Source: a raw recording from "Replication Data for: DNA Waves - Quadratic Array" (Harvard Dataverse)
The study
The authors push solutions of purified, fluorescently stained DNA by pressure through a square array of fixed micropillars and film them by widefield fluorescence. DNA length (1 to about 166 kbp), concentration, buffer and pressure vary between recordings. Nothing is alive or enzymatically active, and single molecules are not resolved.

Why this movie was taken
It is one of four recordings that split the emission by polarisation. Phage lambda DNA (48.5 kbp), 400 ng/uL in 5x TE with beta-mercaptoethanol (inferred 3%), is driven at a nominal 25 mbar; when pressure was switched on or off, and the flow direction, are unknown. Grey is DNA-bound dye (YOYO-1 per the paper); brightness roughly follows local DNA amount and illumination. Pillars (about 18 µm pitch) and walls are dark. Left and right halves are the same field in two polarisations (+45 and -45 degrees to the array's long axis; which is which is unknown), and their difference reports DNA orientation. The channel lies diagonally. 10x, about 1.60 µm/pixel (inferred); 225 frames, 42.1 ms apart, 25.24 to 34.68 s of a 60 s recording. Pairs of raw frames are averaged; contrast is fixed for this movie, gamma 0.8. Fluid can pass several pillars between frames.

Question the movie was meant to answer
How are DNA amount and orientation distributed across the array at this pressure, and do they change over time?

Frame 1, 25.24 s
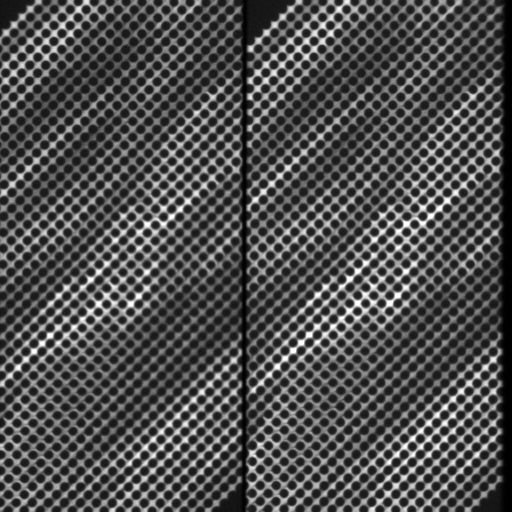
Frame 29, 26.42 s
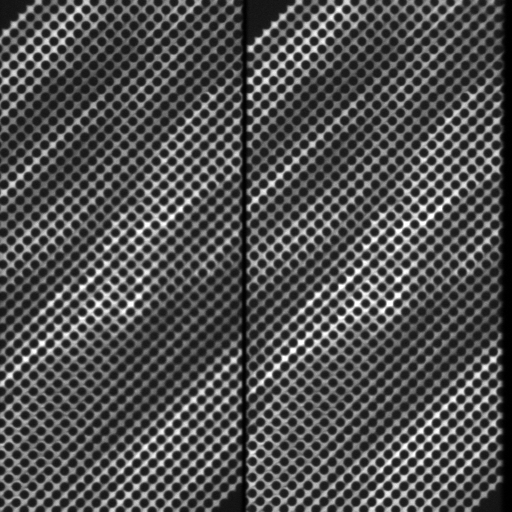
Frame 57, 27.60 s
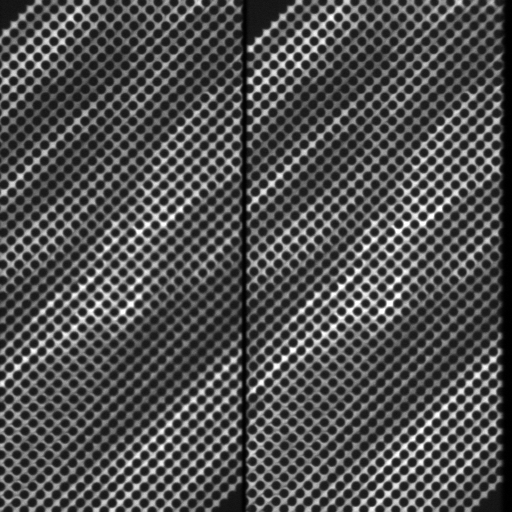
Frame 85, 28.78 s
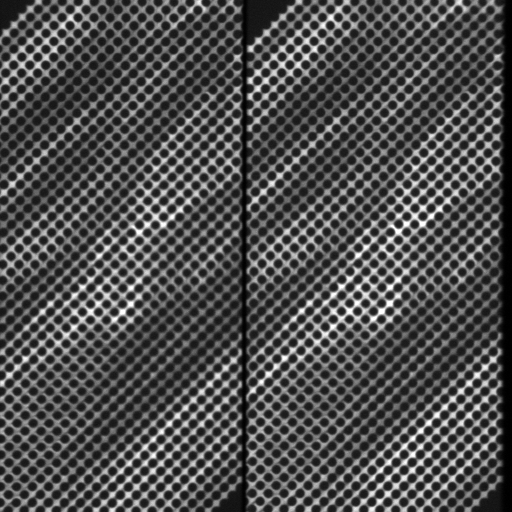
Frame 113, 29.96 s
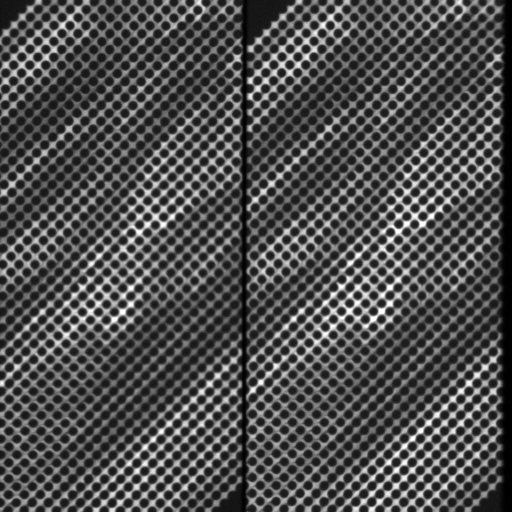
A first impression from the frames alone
One DNA-rich band splits in two: its upper step stays near the same pillars and gains DNA while its lower end creeps away. Seen: the lower end moves down its rows by about three pillar spacings. The upper step stays by nearly the same pillars and brightens by about a fifth (notes), and the stretch between them thins. By about 32 s there are two compact bodies. A passively carried pattern should move every edge along its rows, so a near-stationary edge beside moving ones needs converging flux. Inference: thinner, faster solution runs up behind denser, slower solution and makes a kinematic shock, or elastic stress at the step raises local resistance. A shock that stands still while the fluid moves would be a nucleating DNA wave at far lower speed than the regime reported for device-scale waves. The background does not explain this.

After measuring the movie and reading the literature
Dense DNA patches creep while thinner solution overtakes
In one recording of DNA solution seeping through a forest of pillars, brighter (DNA-richer) solution moves several times slower than dimmer solution beside it, and the corner of one rich patch stays by the same pillars for nine seconds, but the patch does not break in two.

The source article could not be opened, and there was no second low-pressure recording, so everything below rests on one clip of 9.4 s. The split fails its test: two maxima were there at the start and the saddle between them rises, although the waist narrows.

DNA solution is creeping through square-packed pillars, with bands of differing brightness. The question was whether one rich band splits because its upper step stalls and collects DNA.

The stall is real but narrow. In 2 of 11 lanes the crest stays within about 1 µm/s of rest, one of them wandering by 24 µm; in 7 lanes crests move at 6-14 µm/s. Two more lanes, in the lower body, are also slow, so the step is not unique. It is not a bright spot in the fast-flow movie and its 24 pillars look normal, but the two movies may not show the same stretch, and a hidden clog remains possible.

The gain is smaller and elsewhere than described. The two still lanes change by +2% and -6%. The rise of about a fifth is in adjoining lanes, beside lanes where richer crests move in; the step box as a whole gains 5%. Bright area grows across the field, at the step and in the lower body alike.

Fine streaks in the lanes make the flow itself visible. Median speed falls from 33 to 7 µm/s from dimmest to brightest fifth in one half, and from 25 to 6.5 in the other. The trend holds across 26 lanes (rho -0.70) and within 19 of 23; four go against it. Synthetic streaks at 4-45 µm/s came back within 1.5 µm/s in 45 of 46 accepted windows and no shuffled window passed, but motion at 1-2 µm/s is nearly invisible to this filter, so speeds in the step are biased upward. With weaker filtering, one step lane is itself nearly stalled at 2-3.5 µm/s, and in the other material moves through at about 2.5-8.

What is seen is that rich solution is slow and the step lies in a slow pocket. The cause is inferred: resistance rising with DNA concentration, as in miscible viscous fingering. A Darcy simulation fits better than uniform drift, but a one-dimensional version is nearly as good and neither the step's position nor its compact shape is reproduced. A shock is not established, and some DNA build-up relative to solvent remains open.

The nearest paper opened attributes low-speed stripes to sample concentration fluctuations and inlet focusing; I found no speed against brightness or stalled step in the passages read. The deciding experiment is tracer beads with cross-lane velocity over the full 60 s, at several positions and pressures.

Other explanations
1. Kinematic shock or nucleating wave at the step (first reader): about 12%. For: streaks upstream of the step run 10-11 µm/s against 4-7 in it; passive model misses the compact corner. Against: the 2 still lanes gain +2% and -6%; rich area grows as much in the lower body; lanes 401 and 418 are also slow. In an incompressible fluid, slowing along a lane can be met by sideways flow without DNA build-up.
2. DNA moving relative to solvent (stress-driven migration or trapping between pillars): about 15%. For: area above the starting 98th percentile grows 65% with constant total. Against: field SD constant, maxima rise only 0.5-7%; lattice smoothing and flow through the field edges could produce the area change.
3. Local clog or pillar defect: about 10%. For: fixed place and nearly stalled material in lane 386 throughout. Against: 24 normal pillars at 10x; no mark in the 1000 mbar mean. Same device position unproven; a sub-resolution clog or floor defect is not excluded.
4. Optical or illumination cause: about 3% at the step (26th percentile in the 1000 mbar mean, both halves agree); may inflate the lower body (97th).
5. Everything moving at local drift speed, with the fixed step only apparent: fails for lanes 370 and 386, but arrival of richer crests in adjoining lanes may explain much of the 'fifth'. Remaining about 5%.

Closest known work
Nearest opened: PMC10893274. Same DNA, concentration, buffer and quadratic array, with low-speed stripes and high-speed waves. Left as new: lane speeds falling with brightness, and a near-still step in 2 lanes, in one low-pressure clip. It also marks, in a disordered array, a region switching from low to high DNA concentration and low to high velocity, which is the opposite sign of coupling in another geometry.
PMC10603618 (opened): triangular pillars; stable DNA-depleted dead zones at low flow, waves at higher De; no stalled band edge in the passages read.
PMC9611613 (opened): long DNA in DLD arrays, streams stable at 53-630 µm/s and unstable at mm/s; no slow dense bands in the passages read.
PMC6473764 (opened): two-fluid model with stress-induced migration changing concentration; supports rival 2 in principle, other geometry.
PMC7722355 (not opened; abstract): viscosity-dependent miscible displacement in layered porous media, the general mechanism proposed.
PMC7366636 (not opened; opening only): local viscosity maps in porous structures; no mention of DNA bands in the opening.

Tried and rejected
Frame-to-frame residual correlation: its control at 1% amplitude returned 1 px for a true 3 px, so it was replaced by lane-resolved slant stacks. First slant stack locked onto static pillar texture (false group at 0-2 µm/s, rho only -0.36). Temporal detrending (quadratic in a check, linear) removed that group, but a check shows it also hides real motion at 1-2 µm/s. End-point crest speeds in a check included jumps between crests (for example lines 342, 350, 390) and treated lines 8 apart as lanes; replaced by continuous tracking in physical lanes. Saddle, box-total and neck tests gave no deepening gap. The 1000 mbar mean was used only as a fixed-spot check, not as a flat field, because few independent patterns pass in 4.7 s. Darcy model: better overall than uniform drift, fails at the step. Both polarisation halves give the same kymographs, so no orientation change was found.
Could processing make the result? Averaging raw pairs blurs streaks by under about 2 µm at the speeds seen and cannot create a speed-brightness trend. Fixed contrast with gamma was inverted before measurement; the inversion is approximate, so percentages are too. My lattice smoothing could create the rich-area growth. The 9.4 s excerpt limits 'stationary' to that time and cannot show whether the step was there earlier or later moves off.

